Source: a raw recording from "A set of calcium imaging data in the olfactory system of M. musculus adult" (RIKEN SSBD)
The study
In vivo two-photon GCaMP imaging of the adult mouse olfactory system (sensory neuron cell bodies, their axon terminals in glomeruli, mitral/tufted cells), comparing activity during nasal airflow and during odors at several dilutions.

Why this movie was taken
It is one trial of a series on mechanosensory (airflow) responses, filming olfactory sensory neuron cell bodies in the olfactory epithelium of a living mouse. GCaMP (variant not recorded) brightens when calcium rises. Artificial sniffing, one cycle per 0.6 s (inferred), probably followed by an unnamed odor; site and odor are inferred from a folder name. Stimulus times were not recorded; odor onset at about 49 s is an estimate from signal timing in sampled trials of the series. Both panels show the same 509 x 24 µm strip, 0.66 µm per pixel. Top: fluorescence (gray). Bottom: dF/F against the mean of 42-47 s, blurred: black no change, red +18%, yellow +48%, white +90% or more, blue -15%, cyan -30%. 282 frames, 0.106 s apart, each the mean of 3 scans, covering 30.0-59.8 s of a 60 s recording. No motion or bleaching correction; airflow may move the tissue. The trial was not chosen for what it shows and may be uneventful.

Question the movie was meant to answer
Does calcium in these cell bodies change during artificial sniffing and the probable odor period, and if so when and in which parts of the strip?

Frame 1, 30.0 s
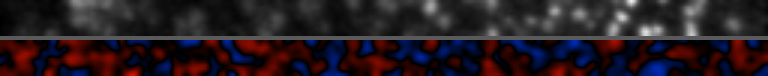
The strip runs through the olfactory epithelium, where sensory neuron cell bodies lie packed together. Each neuron sends a dendrite to the mucus, ending in cilia, and an axon to a glomerulus in the olfactory bulb. From other work, a mature neuron typically expresses one odorant receptor. Binding drives Golf and adenylyl cyclase III, cAMP opens cyclic-nucleotide-gated channels, and calcium-activated chloride current adds to the depolarization. The resulting spikes open voltage-gated calcium channels in the soma, the signal GCaMP should mainly report here. Some of these neurons also respond to airflow pressure, apparently through the same cAMP cascade, so the trial asks whether sniff-like airflow raises somatic calcium and what a probable odor adds.

At 30.0 s the neurons show no coordinated response. Compact GCaMP spots, about the size of single somata, are crowded and bright toward one end of the strip, while elsewhere the tissue is dimmer and blurrier. Those bright cells may express more GCaMP, hold higher resting calcium or lie better in focus; one frame cannot separate these. Relative to the later 42–47 s reference, small patches sit mostly within about 20% above or below, unrelated to the brightest somata. That mosaic probably reflects photon noise and slight tissue movement, with any spontaneous firing buried in it.

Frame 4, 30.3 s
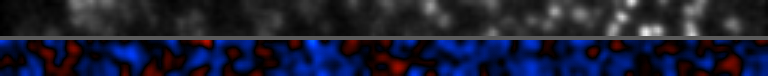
The sensory neurons still show no calcium response. Over these 0.3 s, about half of one inferred sniff cycle, the same somata keep their places and nearly the same brightness, and none rises and stays up. Patches above and below the 42-47 s reference are rearranged within 0.1 s. Somatic GCaMP usually takes several tenths of a second or more to decay, so a real transient should persist in the same cell across these frames. This supports the earlier reading that the mosaic is mostly noise.

By the last frame, most of the strip has slipped about 3% below reference, including dim tissue and several bright somata. The bright pair at the crowded end goes the other way, climbing from several percent below reference to about level with it. Neurons expressing different receptors would be unlikely to lose calcium together this quickly, and a general loss of intensity would have dimmed the pair too. A small shift of the tissue, possibly driven by airflow, is therefore more likely, carrying some cells out of focus and others in. A shared fall in calcium between sniffs cannot be excluded from one dip; it would have to recur every 0.6 s, and even then airflow-locked movement could mimic it.

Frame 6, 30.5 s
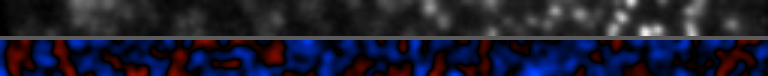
The sensory neurons remain at baseline, with no calcium transient visible over these 0.2 s. The bright somata hold their positions and nearly their brightness, and the dim tissue keeps rearranging from frame to frame, as expected of noise.

One possible exception is a fairly dim soma near the crowded end. Signal on or beside it stays about 6% above the 42-47 s reference in all three frames, although its outline shifts and the cell itself does not visibly brighten. It moved above reference just as most of the strip moved below. Spontaneous firing could do that, but so could a small displacement that brings this cell toward focus while carrying others away from it, and the bright pair also holds at or above reference during the same dip.

The strip-wide shortfall persists at 30.4 s and eases somewhat by 30.5 s, when more patches sit above reference. A dip of a few tenths of a second would fit within one inferred 0.6 s sniff cycle, but a single partial recovery does not establish a rhythm. Its opposite sign in a few somata favors movement over either a shared fall in calcium or a fluctuation in intensity.

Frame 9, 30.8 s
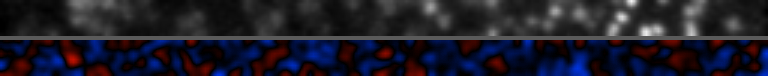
The sensory neurons still show no clear calcium response, but the strip-wide level has swung again. More tissue sits slightly above the 42-47 s reference at 30.6-30.7 s, then much of it falls back below by 30.8 s. Most bright somata scarcely change, but the bright pair dips a few percent below reference as the rest of the strip rises. A drop across much of the strip within 0.1 s is faster than somatic GCaMP usually decays, and an intensity fluctuation would not dim some cells while brightening others. Slight movement therefore explains it better than calcium leaving many neurons together. The timing could fit a 0.6 s sniff cycle, but one rise and fall cannot establish that.

One dim, blurred soma away from the crowded end has signal on or beside it modestly above reference throughout, strongest at 30.6-30.7 s and faint by 30.8 s. Weak spontaneous firing is possible, but the patch shifts and peaks with the general rise, so movement could also produce it. The earlier candidate near the crowded end is now slightly below reference while the strip is up. It keeps moving against the strip, which weakens the case that it held raised calcium.

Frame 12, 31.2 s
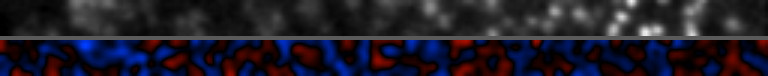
The sensory neurons still show no clear somatic calcium transient, but the strip-wide dip has now recurred. Most tissue lies below the 42-47 s reference at 31.0-31.1 s, then much of it returns to or above reference by 31.2 s. The earlier trough was near 30.3-30.4 s, so the spacing is roughly 0.6 s, as expected if each artificial sniff acts on the epithelium. Two dips make a sniff-locked rhythm more plausible without proving it. The recovery takes only about 0.1 s, and the bright pair at the crowded end again runs opposite to the rest: it is slightly above reference in the dip and slips back as the strip recovers. Synchronized calcium changes would not give neighboring cells opposite signs, whereas airflow-driven movement in depth would bring some somata into focus as others leave it.

Two places depart somewhat from this shared swing. Tissue on and beside the broad blurred patch far from the crowded end stays below reference at 31.2 s, perhaps from local displacement or lower calcium than later. A dim, isolated soma at the crowded end has signal on or beside it slightly above reference from 31.0 s. It was also slightly up in the previous dip and does not visibly brighten, so displacement is likelier than firing.

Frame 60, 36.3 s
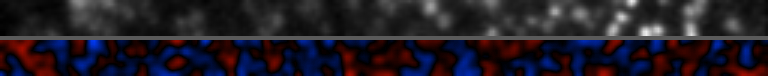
The sensory neurons are at essentially the same calcium level after roughly eight inferred sniff cycles. The same somata remain bright, and none has gained a lasting rise. Somatic GCaMP usually decays too slowly to reset fully within 0.6 s, so growing responses to each sniff should pile up, and no such build-up appears. A steady airflow-driven level also present at 42-47 s would be hidden, because that period is the reference.

The shared swing continues: much of the strip is below reference at 35.2 s, above it at 35.4-35.5 s and below again at 35.7-35.8 s. This strengthens the case for a sniff-locked rhythm. Dim mid-strip tissue rises most, but loses that rise within about 0.2 s, so airflow-driven movement still fits better than calcium, although a small sniff-locked calcium component is possible. The broad blurred patch and isolated soma noted at 31.2 s show no sustained departure, making both weaker candidates for real calcium differences.

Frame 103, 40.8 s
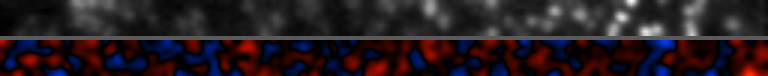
The sensory neurons hold the same calcium state after roughly seven more inferred sniff cycles. The same somata stand out at unchanged positions and nearly unchanged brightness, and no cell or region carries a rise through the final cycles. Repeated airflow is therefore not driving calcium progressively upward here. A weak response that has already reached steady state would still be hidden by the 42-47 s reference.

The shared swing persists: tissue is mostly above reference at 39.7-39.8 s, below at 40.0-40.1 s, above at 40.2 s, below again by 40.5-40.7 s and above at 40.8 s. The last two upswings are about 0.6 s apart, supporting a sniff-locked rhythm. Much of the strip falls between 39.8 and 40.0 s, again probably too fast for somatic GCaMP decay, so tissue movement remains the better explanation.

At 40.8 s a stronger patch appears beside the dim isolated soma at the crowded end, but one frame without visible brightening of that cell does not establish firing.

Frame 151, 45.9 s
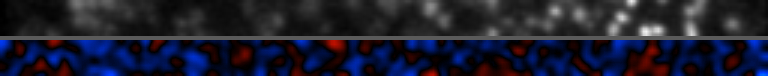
The sensory neurons reach the end of this stretch, about 3 s before the estimated odor onset, with no visible change in resting calcium. The same somata remain bright in the same places, and none holds a rise through the last cycles. These frames lie inside the 42-47 s reference, so values near zero are expected here. The better evidence is that the earlier frames also swung around that level, which argues against slow calcium build-up or marked bleaching since 30 s.

The shared swing dips at 44.7-44.8, 45.3-45.5 and 45.9 s, with rises between, about 0.6 s apart, strengthening the case for a sniff-locked rhythm. Much of the strip still falls within 0.1-0.2 s, favoring tissue movement, though a small calcium component could ride on it. The patch at the crowded end near the isolated soma reappears with the 45.6 s rise and is gone by 45.8 s, so firing there looks less likely.

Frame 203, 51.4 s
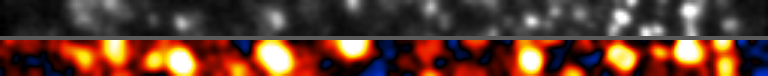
A subset of sensory neurons has now raised somatic calcium strongly, the trial's first clear response. Three sites, two toward the dim end and one in the crowded end, leave baseline together at about 48.4-48.5 s. Four or five more follow by about 48.9 s, and weaker ones become detectable by about 49.1 s. Most reach half their rise between 48.8 and 49.6 s and stop climbing near 51 s. By 51.4 s five sites exceed +90%, and about nine others sit between roughly +40 and +70%. Somata that were barely visible at 45.9 s now stand out in place. A bright pair at the crowded end changes by no more than about 1%, so high resting fluorescence does not predict responsiveness.

The rise spans several inferred sniff cycles while the weaker shared swing continues around it. This persistence and cell selectivity fit calcium much better than movement. The timing suits the probable odor, although the first cells move about half a second before the estimated 49 s onset, so odor probably reached the epithelium slightly earlier than estimated. Neurons whose receptors bind it would depolarize through the cAMP cascade and fire. Different latencies could reflect receptor affinity or when odor reaches each cell, though a small response also takes longer to clear the noise. Repeated sniffs and slow calcium or GCaMP kinetics could both stretch the climb over 2-3 s. A changed airflow stimulus cannot be excluded. Fainter elevation around responders may include their out-of-focus light.

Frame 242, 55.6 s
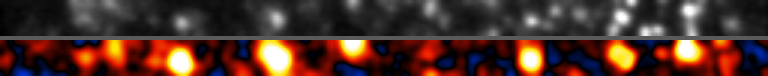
The responding sensory neurons still hold raised calcium about 7 s after the rise began, but their calcium is falling at very different rates. The same five sites remain above +90%, where the map saturates. Fluorescence itself shows that they have declined: averaged over a sniff cycle, the slowest keep about 90% of their 51-52 s gain and the fastest of the five about two thirds. The response beside the bright cluster slips from about +60% to just over +50%. The clearest loss is on or beside the isolated soma at the crowded end, from about +50% to roughly +20%. Sites at the opposite end fade less, keeping about half to three quarters.

These losses were present by 54.4 s and persist through the upswings at 54.7 and 55.2 s, so sniff-phase movement does not explain them. The bright pair still scarcely changes, which argues against a general drift. Out-of-focus light from fading neighbors is not enough either, because the weak sites lose half or more of their signal while the strong neurons beside them keep about 80-90%.

Weakly driven neurons may be adapting, since in other work calcium-calmodulin inhibits the cyclic-nucleotide-gated channels during prolonged cAMP signaling (PMC7198493). Alternatively, the odor may be thinning or over, with cells clearing calcium at different speeds. GCaMP may exaggerate the contrast, because a nearly saturated indicator hides loss in the strongest cells. Without stimulus times, these cannot be separated.

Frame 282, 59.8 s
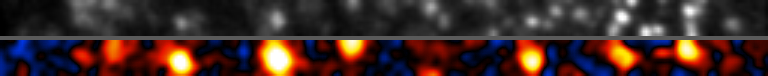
The strongest sensory neurons are still loaded with calcium when the movie ends, more than 11 s after their rise began, yet every responder has kept declining. Averaged over the last two sniff cycles, the best-sustained of the five strong sites keeps about four fifths of its 51-52 s gain and the least about half. Their cores stay near or above +90% but all shrink. Beside the isolated soma, only about a tenth to a sixth of the gain is left, so that weak response has largely subsided. The moderate sites toward the dim end have also lost ground, from roughly +57 to +42% and from +34 to +19% on sniff-averaged signal, although their weakness in the very last frame is partly a trough of the shared swing.

The fall is smooth, without a sudden shut-off that would mark odor offset. Such unequal decline could reflect odor still arriving or lingering in the mucus with adaptation differing between cells. It could equally be slow calcium clearance after the odor ended, so continuing drive is not required.

Overall, a sparse subset responded during the probable odor period. Artificial sniffing alone produced no clear somatic rise, though a steady airflow response within the reference would be hidden.

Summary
Each olfactory sensory neuron turns receptor binding at its cilia into cAMP, channel opening and spikes; from other work, those spikes admit the somatic calcium that GCaMP mainly reports here. From 30.0 s to about 48.4 s, artificial sniffing produced no clear somatic transient. Most of the strip swung by a few percent every 0.6 s while a few somata swung the opposite way, as expected of airflow-driven movement.

A sparse subset then responded. Three sites rose first, at about 48.4-48.5 s, and others followed over the next 0.6 s or so. The kymograph, sampled through one of the first, reaches the map's +90% ceiling about 1 s after its onset, and its calcium stayed high for over 11 s. By 51.4 s five sites exceeded +90%, and about nine others lay between roughly +40 and +70%. Most responders stopped rising near 51-52 s and then declined at unequal rates. At the end the five strong sites kept about 50-80% of their gain, and the weakest responders as little as a tenth. Receptor-specific odor drive explains this selectivity best. Adaptation, the end or thinning of the odor, and slow calcium clearance could each shape the decline.

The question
The movie answers partly. Calcium clearly rises in the probable odor period: the first responders depart from baseline at about 48.4-48.5 s, about half a second before the estimated 49 s, and the 51.4 s frame shows responders scattered along the whole strip, with little-changed tissue between them. The 59.8 s frame shows the strongest still raised. Three sister trials of the same strip show the same sites responding at similar times.

For sniffing alone, 30.0, 30.8 and 36.3 s show no clear or accumulating somatic response. A steady airflow response would be hidden because the reference itself comes from 42-47 s, and small sniff-locked calcium changes cannot be separated from movement. Missing stimulus records leave the odor attribution, and whether odor ended before 59.8 s, unproven.

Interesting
1. Responders stop rising at nearly the same time but decline unequally: between 51-52 s and the end the best-sustained strong site loses about a fifth of its gain, another about half, and the sites beside the isolated soma more than four fifths. Neurons may differ in receptor affinity, adaptation or calcium clearance, and GCaMP saturation may flatter the strongest. I am confident of the difference, not its cause. Sister trials show nearly the same ranking, so it belongs to the cells or their location rather than to chance. Test with unclipped traces across timed odor dilutions and durations.

2. The brightest resting pair does not detectably respond, while some responders were nearly invisible beforehand. Resting GCaMP probably reflects expression, focus or calcium level rather than odor sensitivity; the pair may carry other receptors or be unhealthy. I am confident of the mismatch in this trial. Test with an odor panel, forskolin and a calcium-independent co-label.

3. During sniffing, the bright pair and a few neighboring somata brighten by about 2-4% when the rest of the strip dims, and the same cells do so in sister trials. Movement in depth would bring them into focus as others leave it; I am fairly confident of movement, but a small calcium or mechanosensory component could hide beneath it. Test with a calcium-independent red co-label, volumetric imaging, and no-airflow and airflow-only trials of the same cells.

